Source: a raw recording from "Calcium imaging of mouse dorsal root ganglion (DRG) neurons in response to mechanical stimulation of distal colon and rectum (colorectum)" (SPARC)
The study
The authors remove mouse colorectum with spinal nerves and T12 to S1 DRGs still attached, keep it in 32–34°C Krebs solution, and image whole ganglia while stimulating the colorectum by distension, mucosal shear and chemicals. The aim is to characterise the chemosensitivity of colorectal afferents and locate them in thoracolumbar and lumbosacral DRGs.

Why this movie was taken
It is one of many recordings across mice, ganglia and stimuli, collected to survey which neurons respond. Here: S1 DRG, female, 20.1 weeks, zymosan group (treatment not explained in the record). The stimulus, inferred from the file name, is probably graded distension (15 to 60 mmHg); onset times are not recorded. VGLUT2 sensory neurons express the calcium indicator GCaMP6f (brighter when calcium rises); only a small share of a ganglion's neurons serve the colon. Widefield. Top: fluorescence, reduced in size. Bottom: same field, aligned, each spot's rise over baseline relative to its surroundings (black none, white 4%), lightly smoothed; it hides field-wide changes, and focus shifts, movement, debris or dust can light it up. 166 frames, one in 12 of 1982, so brief events can be missed. No time stamps (complete recordings last about 30–35 s); scale unknown.

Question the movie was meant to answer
Do any neurons in this ganglion change their calcium signal during the recording and, if so, which and when?

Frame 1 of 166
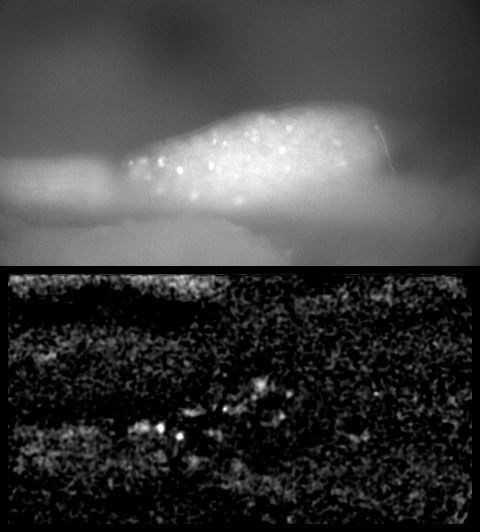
The S1 ganglion holds the cell bodies of sensory neurons, each with one axon that splits toward the periphery and the spinal cord. It appears here as a tapered swelling continuous with a blurred nerve or root trunk at its narrow end. Colonic afferents usually reach S1 through the pelvic nerve. When the gut wall stretches, mechanically gated channels in their endings depolarise them, and spikes run to the ganglion and can invade the soma. Voltage-gated calcium channels then open, and GCaMP6f reports the calcium that enters. The probable distension therefore asks which few VGLUT2 neurons among many are wired to the colon, and at what pressure they fire.

For now the ganglion looks mostly at rest. A few dozen somata or fewer stand out against a diffuse glow from deeper, out-of-focus cells and axons. Steady brightness could mean high resting calcium, strong expression, poor health or a superficial position, so it does not identify responders. Two bright somata near the tapered end, and fainter ones further along, already exceed baseline in the change map. They may be spontaneously active or settling from earlier activity, but bleaching or a slight focus difference would also favour such bright cells. One frame cannot show an evoked response.

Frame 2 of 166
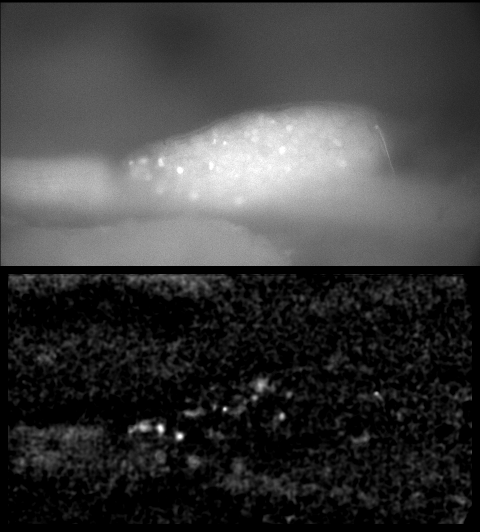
No neuron clearly starts to respond in this interval, which is only about 0.2 s if the whole recording lasts 30–35 s. The two bright somata near the tapered end, the small group beside them and the fainter cells further along the ganglion hold almost the same elevation, while the grain around them fades. Their signal is therefore not single-frame noise.

Persistence alone does not show firing. Calcium in a sensory soma is cleared over hundreds of milliseconds to seconds, so a neuron that had fired before the recording began could look this steady. However, the tip of the thin thread at the ganglion's far end, probably a stray fibre rather than a neuron, is also slightly above baseline. That makes a small focus or position difference, or early bleaching, more likely for at least part of the pattern. A slow common decline would favour bleaching or settling, whereas a separate rise in one soma would point to spiking.

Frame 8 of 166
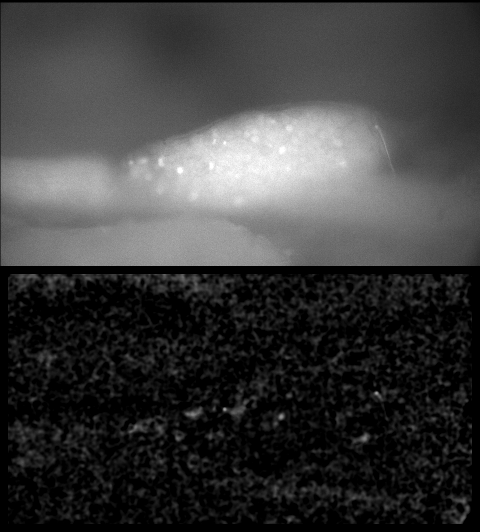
No neuron visibly starts to respond. Instead, the S1 somata that began above baseline are fading: the two bright cells near the tapered end fall fastest over the first few frames and are nearly at baseline about 1.2 s later. The group beside them, a patch near the ganglion's upper margin and several dimmer, blurred cells lower down fade over the same period, as does the weak signal in the nerve trunk. A decline shared by so many cells and the trunk fits early bleaching or optical settling better than spiking. Calcium clearance after earlier firing could also take about this long, so it remains possible for the two brightest cells.

A small mid-ganglion spot, its neighbouring patches, one soma further along and a patch toward the far end fade little. The fibre tip also persists although it is not a neuron, so a lasting signal here need not mean calcium; small movement or focus differences probably explain at least some of these persistent signals.

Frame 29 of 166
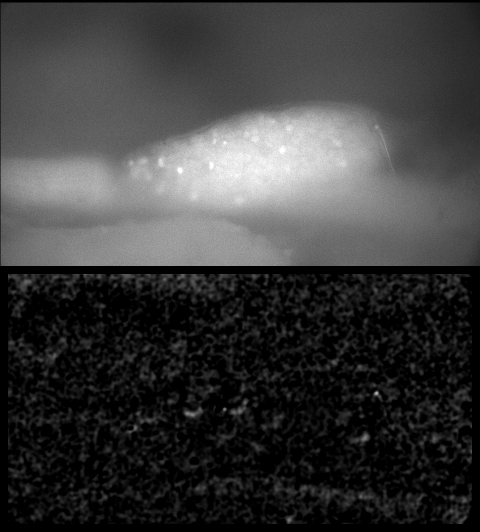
One S1 neuron probably gives a weak, brief calcium signal, and otherwise the ganglion stays quiet over about 4 s. About 2 s into the interval a soma near the lower margin, normally lost in the background glow, brightens by about 1.5% for roughly 0.6 s and fades again. No crescent or neighbouring cell changes with it and the ganglion holds its position, so one or a few spikes are likelier than refocusing. With no sign of a stimulus, this would be spontaneous firing.

The soma past mid-ganglion that had held its signal loses most of it within the first second or so, joining the shared decline late. Slow calcium clearance could explain its fade, but no onset was seen to show that it had fired.

The other signals that remain look less like active neurons. The patch near the upper mid-ganglion is crescent-shaped with no distinct soma beneath it, and a cell at the tapered end shows a lit rim around a dark centre. Calcium entering a spiking soma should brighten the cell body, whereas slight movement or refocusing brightens edges. The fibre tip also persists. This is probably the pre-stimulus period, though brief transients may be missed.

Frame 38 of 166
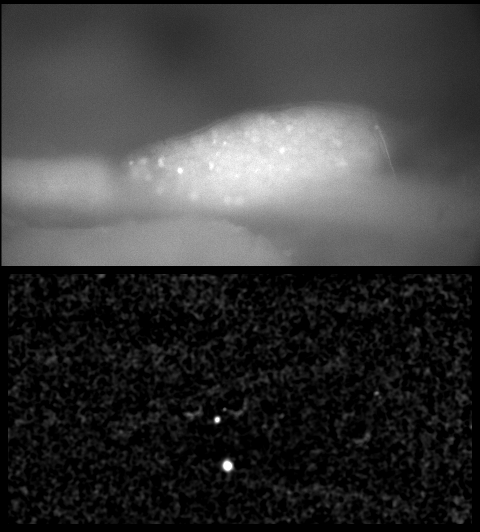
Two S1 neurons switch on one after the other, the first clear evoked-looking responses in this ganglion. A soma near the lower margin, previously lost in the background glow, rises within about 0.4 s to stand out beside an already visible neighbour that does not rise, reaching about 10% above baseline. Roughly 0.8 s later a smaller spot in mid-ganglion, probably a second soma, follows and reaches about 6%. Both are compact and filled, and the rest of the ganglion stays quiet, so calcium entry during spiking explains them far better than movement or refocusing.

Both stay up through the interval, which suggests repeated spikes, although slow calcium clearance could contribute and the map's 4% ceiling hides any early decay. As the first cell switches on, the ganglion begins to creep by about a fifth of a soma's width and stays displaced. That is too little to create either signal, but it is what a filling colon tugging on the attached nerves would do, so distension has probably begun. The lag between the cells would then reflect different pressure thresholds or receptor locations: even slow C-fibres should carry spikes from the colon in around a tenth of a second. With no recorded onset, spontaneous firing remains possible but less likely.

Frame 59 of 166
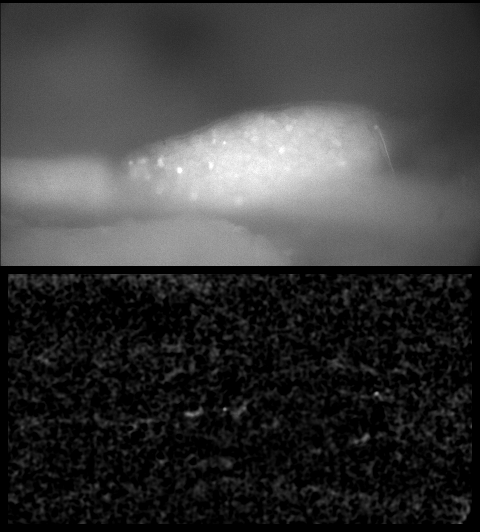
Both responding neurons return to baseline, but probably for different reasons. The lower-margin soma begins to fall while the ganglion is still held in its slightly displaced position: its calcium signal drops from about 9% to 4% above baseline over some 2 s, out of sight under the map's ceiling at first, and then fades smoothly until it is lost again in the background glow beside its unchanged neighbour. If the displacement marks held pressure, this cell is adapting, its spiking slowing while pumps and mitochondria clear the calcium.

The mid-ganglion soma weakens only partly, brightens slightly again, then drops within about 1 s just as the ganglion slides back toward its earlier position. That timing fits a slowly adapting ending that loses its drive when the gut wall is released. The rebound before it may be a few extra spikes, but it is small enough to be uncertain.

No other neuron joins in. The crescents and fibre tip outlast both cells and strengthen slightly together as the ganglion slides back, further evidence that these signals come from small movement. A spontaneous bout remains possible, but it would not explain why the mid-ganglion cell stops when the tissue moves.

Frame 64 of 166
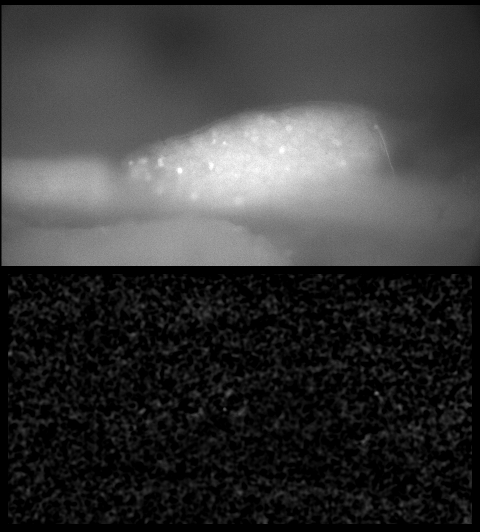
No S1 neuron starts or resumes a calcium response over this interval of about 1 s. The lower-margin and mid-ganglion responders both stay near baseline, so their bouts have not recurred here.

What changes is the ganglion's position and probably its focus. The mid-ganglion crescents and the patch toward the far end persist at first, then nearly all of this signal disappears together in the last 0.4 s as the whole preparation starts to shift. A few somata toward the far end look crisper. Separate neurons would be unlikely to clear calcium in step and this abruptly, whereas a small movement would alter all these edges at once; this strengthens the earlier movement reading. The fibre tip and a tiny mid-ganglion spot remain only faintly.

The shift resumes in the same direction as the smaller one that accompanied the first responses. It is therefore probably tension passed along the attached nerves as the colon is distended again, although bath or stage drift cannot be excluded from this recording alone.

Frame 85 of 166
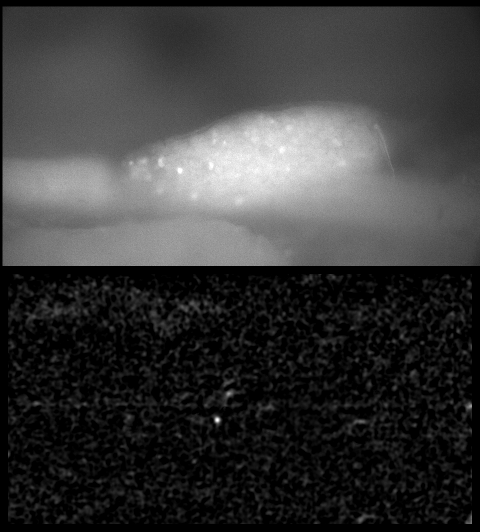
The mid-ganglion cell fires again, for about 4 s so far. Its signal rises within about 0.6 s of the last note, strengthens over the next second or so to 4 to 6% above baseline, then holds and weakens only slightly. It is the earlier mid-ganglion responder: the compact spot sits in the same place, between two visible somata rather than on the rim of either. Repeated spiking with calcium entering faster than it is cleared is therefore likely. The lower-margin responder stays quiet.

The onset follows within about 0.4 s of the tissue shift, and the ganglion then stays displaced, by about half a soma's width, while the cell stays active. A held shift like this fits a distending colon pulling on the nerves, so the neuron is probably being driven by stretch, as it was during the smaller first shift. Refocusing is a poor alternative: the upper crescent returns, the fibre tip fades and some somata soften without following the spot's time course. Only this cell appears recruited; coincident spontaneous firing is possible but now less likely.

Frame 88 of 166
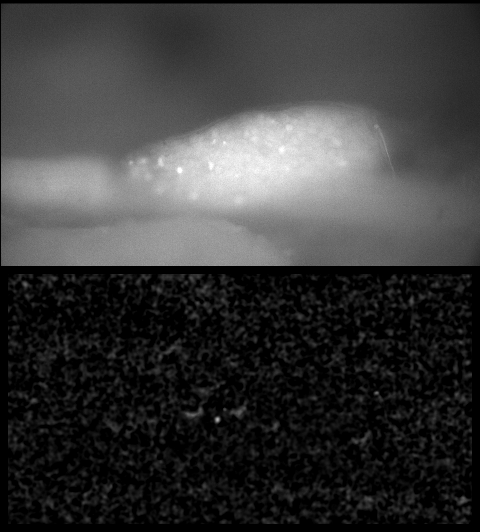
The mid-ganglion cell stays bright for about another 0.2 s, then begins to weaken as the ganglion springs back, without reaching baseline. Its firing is probably slowing as its drive is removed, leaving pumps and mitochondria to clear calcium; GCaMP6f signals normally decay over hundreds of milliseconds or longer. The return brings the tissue close to where it lay before this bout, so release of colon pressure is the likeliest cause of both changes, though drift of the preparation would look similar.

The movement also strengthens the case for a real response. As the preparation shifts, the upper crescent disappears, new crescents form on either side of the cell and the fibre tip returns, while the compact spot keeps its place. An edge signal should have changed shape or side, so calcium entry during spiking remains the better reading, although refocusing could contribute to the late dimming.

No other neuron joins in, and the lower-margin responder stays quiet.

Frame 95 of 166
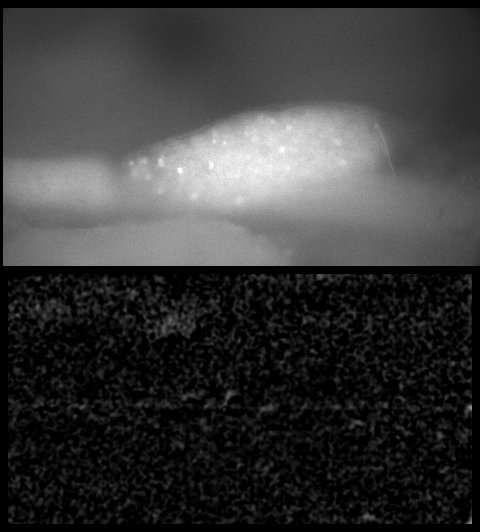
The mid-ganglion cell stops responding: its signal falls smoothly to near baseline over about 0.8 s, ending a bout of roughly 5 s. The crescents on either side of it hold almost unchanged while it fades, so refocusing is an unlikely cause of the dimming. Spiking has probably stopped or slowed sharply, leaving pumps and mitochondria to clear the calcium; a decay this short fits a small soma and GCaMP6f. Because the fall began as the ganglion sprang back and continued while it rested, loss of stretch explains it better than adaptation or the chance end of a spontaneous burst.

The ganglion rests for about 1.5 s in all, then moves again in the last 0.2 s. The crescents vanish, a new edge appears in mid-ganglion, and the whole preparation shifts further than before while many somata sharpen. The diffuse patches that light up beyond the ganglion contain no cell bodies, so they are movement effects. No other neuron is recruited yet. A renewed, stronger pull from the colon along the nerves is the likeliest cause, although drift cannot be excluded.

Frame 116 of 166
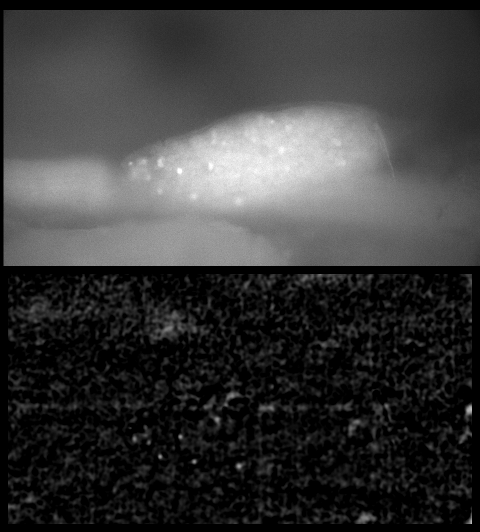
The mid-ganglion cell fires a third bout, beginning about 0.8 s after the ganglion shifts. It becomes a compact, strong spot within about another 0.6 s, holds for roughly 3 s at 4 to 6% above baseline, then falls to about half in the last 0.4 s. It sits in the same place between two visible somata, so this is the same neuron spiking again. Neighbouring crescents barely change as the spot fades, which argues against refocusing.

The ganglion stays displaced throughout, by nearly a soma's width, more than during the previous bout. A third bout following a third, larger shift points to renewed stretch of the colon rather than intrinsic bursting, although no pressure record confirms it. This time the signal starts to fall while the ganglion is still held, so the ending has probably begun to adapt. The lower-margin responder does not join in.

Several somata at the tapered end and lower margin also brighten, but as weak dots on already visible cells, building gradually and together after the shift. They outlast the responder's fall, so focus or position change is more likely than recruitment, although weak shared activity cannot be excluded.

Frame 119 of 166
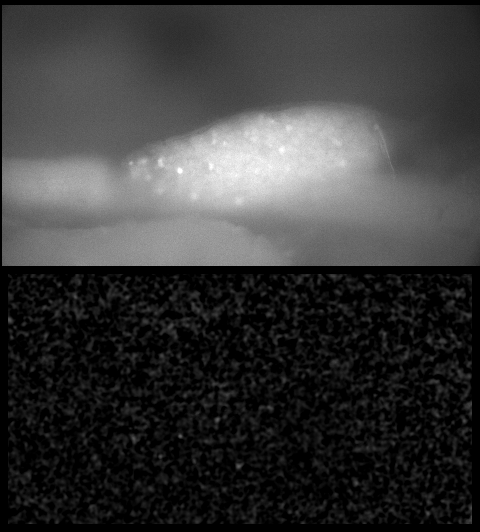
The mid-ganglion responder keeps losing calcium, from about half of its plateau signal to roughly a third over about 0.6 s, and no S1 neuron starts a new response. Its decline began before the ganglion moved, so movement did not cause it; spiking has probably stopped or slowed, and the remaining calcium is being cleared. The lower-margin responder stays quiet.

The ganglion then springs back in the last 0.2 s, nearly to where it lay before this bout. The weak dots on somata at the tapered end and lower margin hold at first, dim slightly, then nearly vanish with this return. The mid-ganglion crescents and the diffuse patches outside the ganglion, where there are no cell bodies, fade with them, and several lower-margin somata soften. Independent neurons would be unlikely to clear calcium in step with cell-free tissue, so weak shared activity in those somata is now less likely. A faint remnant on two or three of them is too small to call firing.

Release of colon pressure is the likeliest cause of such a return after a held shift of about 5 s, though drift cannot be excluded.

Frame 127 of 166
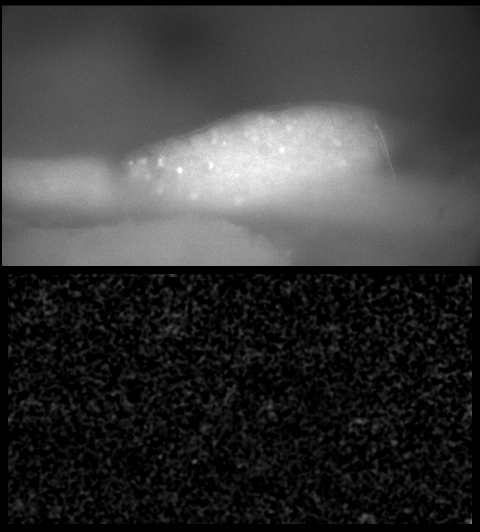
The mid-ganglion responder finishes clearing its calcium in the first 0.6 s or so and then stays quiet, and no other S1 neuron starts a response over this interval of about 1.6 s. The ganglion rests near its original position for nearly all of this time. Silence of the stretch-driven cell while the tissue is relaxed fits loss of drive, as in the previous rest, so adaptation need not be invoked here. The lower-margin responder is also silent.

The weak signals again follow position and focus. The two mid-ganglion crescents return within about 0.2 s, hold for a second or so, then vanish together in the last 0.2 s, along with a pinpoint between them that is too faint to call firing. As they go, dim dots reappear on two already visible somata toward the tapered end, and the ganglion starts to shift once more. This swap between sets of edges is the tissue alternating between a rest position and a displaced one, probably pulled by the colon through the nerves, though bath or stage motion could do the same.

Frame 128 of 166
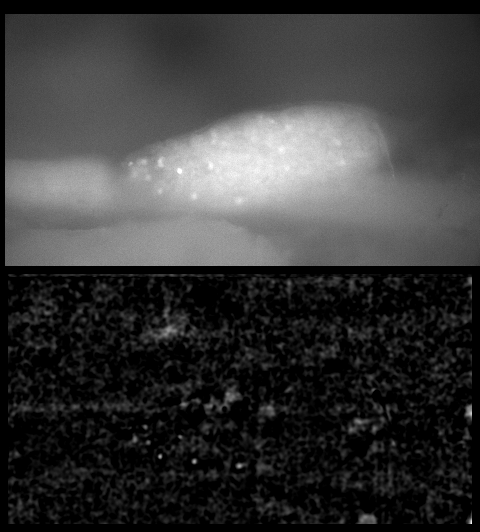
No S1 neuron shows a convincing calcium response in this interval of about 0.2 s. The ganglion instead completes another abrupt shift, by about one and a half soma widths, the largest so far, and its focus changes with it. Somata along the lower margin and at the tapered end sharpen, while several upper mid-ganglion somata and the fibre at the far end soften. This is what a curved ganglion would do if it moved through a shallow focal plane, bringing cells on one flank into focus as others leave it.

The cells that seem to rise are these same sharpened somata. They brighten together as compact dots, along with diffuse patches in mid-ganglion and outside it where no cell bodies lie. Calcium entry in a few neurons would not light cell-free tissue, although a weak rise hidden within one dot cannot be excluded. The small mid-ganglion responder stays quiet.

The shift comes after a rest of similar length to the last one and again exceeds its predecessor. A rising series of colon pressures pulling on the nerves would produce such a staircase, whereas bath or stage motion should not be so orderly.

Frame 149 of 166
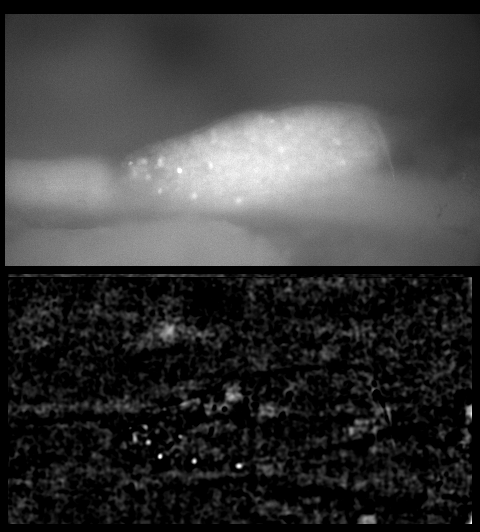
Both earlier responders fire again while the ganglion is held at its largest displacement. The lower-margin soma gives two brief transients, one peaking about 0.2 s after the jolt at some 3.5% above baseline and another about 1.6 s later at some 4%. Each rises within about 0.2 to 0.4 s and decays over about 0.8 s. The somata lit by the jolt, and the patches in cell-free tissue, stay up throughout, so refocusing would not give these separate rises and falls; a short burst of spikes each time is likelier.

The mid-ganglion cell starts later, about 2 s into the hold, peaks at about 3.5% at its usual place and fades within about 1.6 s. If pressure is at its highest, this is a delayed, short response, which suggests the ending has adapted or the axon is failing to follow. Softening of the upper ganglion may also hide part of its signal, so its true size is uncertain. Spontaneous firing would be less regular with respect to the shifts.

The jolted somata hold for about 4 s, slightly stronger, without separate onsets or decays. The ganglion has therefore probably settled into its new position and focus rather than recruited those neurons.

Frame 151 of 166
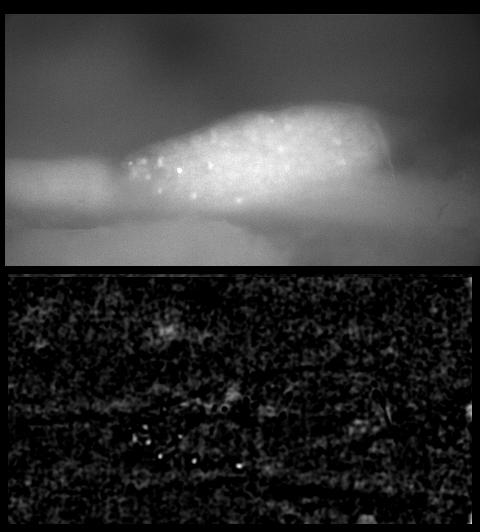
No S1 neuron starts a calcium response over this interval of about 0.4 s, and both the mid-ganglion and lower-margin responders stay quiet although the ganglion is still held at its largest displacement. If that displacement marks sustained colon pressure, both endings have stopped answering it: adaptation, or failure of spikes to reach the soma, would explain silence under continued stretch better than loss of drive.

The somata lit since the last large jolt dim slightly in the change map at the end, together with the diffuse patches in mid-ganglion and in cell-free tissue. Most of these cells keep their brightness in the fluorescence itself and the ganglion has not moved, so this small shared dimming comes largely from the map's smoothing in time and does not report calcium being cleared.

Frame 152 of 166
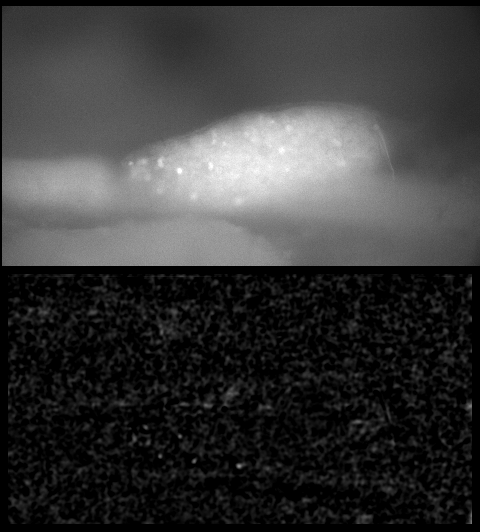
No S1 neuron starts a calcium response over this interval of about 0.2 s, and both responders stay quiet. The ganglion instead springs abruptly back toward its position before the large jolt, covering most of the distance in one step. Upper mid-ganglion somata and the fibre at the far end sharpen again, while lower-margin and tapered-end somata soften, the reverse of the change at the jolt.

The somata lit since then dim together to faint dots, and the diffuse patches in cell-free tissue fade with them. Most of this drop takes a single step, faster than the responders lost their signals, so calcium clearance is an unlikely cause. This reversal is the strongest evidence yet that the jolt refocused these neurons rather than recruited them. The dots that remain, brightest at the lower margin, probably mean the return is incomplete, though a weak calcium rise beneath one cannot be excluded.

The hold lasted nearly as long as the one before it, about 5 s. Release of a timed pressure step would let the ganglion spring back like this, and explains the matched durations better than bath or stage motion.

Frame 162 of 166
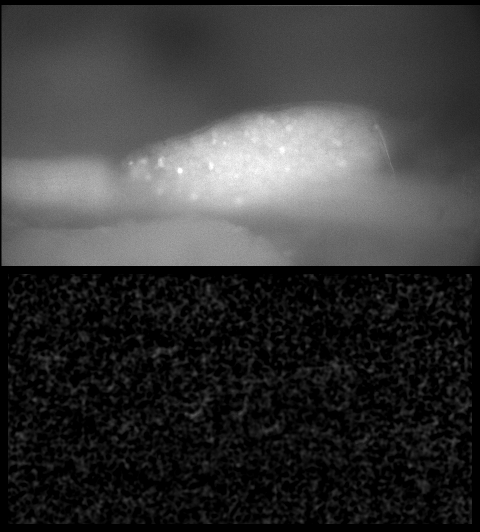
No S1 neuron shows a sustained calcium response over this interval of about 2 s. One compact spot well past mid-ganglion appears within the first 0.4 s, brightens by nearly 3% in a single view, and is gone within about another 0.4 s. It lies roughly a third of the ganglion's length from the mid-ganglion responder, so it is a different cell if it is a cell at all. One or a few spikes could give so brief a signal. No distinct soma is visible beneath it and the tissue is still settling, so refocusing remains possible.

The somata lit by the large jolt drop close to baseline within about half a second, and the patches in cell-free tissue go with them. This completes the return that had looked partial, so the dots remaining in the last note were probably leftover focus difference rather than calcium. Faint crescents then build slowly beside mid-ganglion somata, as they did when the ganglion held its earlier rest positions. Both known responders stay silent in this relaxed state, as a stretch-driven neuron should after release.

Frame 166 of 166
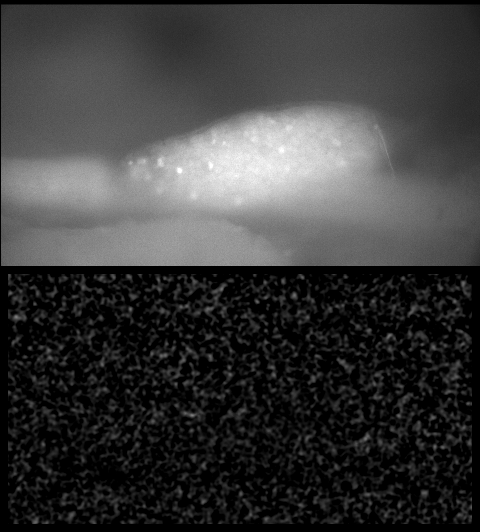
No S1 neuron starts a calcium response in the last 0.8 s or so, and both the lower-margin responder and the small mid-ganglion cell end quiet with the ganglion near its rest position. The crescent beside a mid-ganglion soma holds, then thins, while a fainter one nearby and a weak streak near the lower far end barely exceed the grain. These look like residual position differences, and the stronger grain in the last view spans cell-free areas too.

Over the whole recording, the ganglion was pulled and released four times, each hold lasting nearly 5 s and each pull larger than the last, as graded distension should do. The mid-ganglion cell fired in every hold, with the last two bouts shorter and the last one late and weaker. The lower-margin soma gave the largest response, in the first hold, was silent in the next two and fired two brief transients in the fourth. Such sparse activity fits the small share of S1 neurons serving the colon. The timing makes distension the likely drive, although no pressure record confirms it, and nothing here shows an effect of zymosan.

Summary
S1 sensory neurons carry colon signals to the spinal cord. Stretch depolarises their endings, spikes can invade the soma, and the calcium that enters brightens GCaMP6f. Taking about 0.2 s per frame, the first 6 s showed a shared early fade, probably bleaching or settling, and one faint, probably spontaneous signal in a lower-margin soma. The ganglion was then pulled aside and released four times, at about 6–10.5, 12.5–17, 19–23.5 and 25.5–30 s, further each time. This is probably the pressure series, tugging through the nerves: four 5-s steps were used in this preparation before (PMC6513768).

In the first pull the lower-margin soma rose about 10%, and a small mid-ganglion cell followed 0.8 s later. The lower cell faded during the hold; the mid-ganglion cell stopped at release. The mid-ganglion cell fired again in the second and third pulls, and late and briefly in the fourth, when the lower cell gave two short transients. Other somata that brightened in the later pulls dimmed with cell-free tissue on release, so they were mostly refocused. The recording ended quiet.

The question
Yes: two neurons changed convincingly. The lower-margin soma was active from frame 31 to about 58 and briefly near frames 129 and 137, with a faint event near frame 18. The mid-ganglion cell, at the same place each time, was active near frames 34–57, 65–92, 98–121 and 138–145. A single-view spot far from both, at frame 154, is uncertain. The first three mid-ganglion bouts began within about 1 s of a pull and the fourth about 2 s after it. Distension is therefore the probable cause, although pressure itself was not recorded.

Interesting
1. The ganglion's displacement probably reports the stimulus. A second distension recording of this ganglion has the same rising four-step pattern, with both cells firing in each step, while its two shear recordings lack the steps (high confidence in the pattern, moderate to high in its cause). Test: synchronise displacement with pressure, and repeat with the nerve mechanically isolated.

2. The lower-margin cell answered the smallest pull strongly, then skipped two larger ones, yet it answered all four in the other distension recording. A fixed high threshold cannot explain that; inactivation after strong firing, or failure of spikes to reach the soma, could (moderate confidence in the pattern, low in cause). Test: randomise pressure order with long rests, recording the nerve and soma together.

3. Both cells also fired in the shear recordings of this ganglion, so they may sense stretch and mucosal flow. An earlier survey found no such muscular-mucosal afferents in S1 (PMC6513768). Pressure from the flow, spontaneous firing or inflammation in this zymosan-group mouse could explain the difference (low confidence). Test: measure pressure during flow, probe each cell's receptive field with mucosal stroking and pure stretch, and compare saline-treated mice.

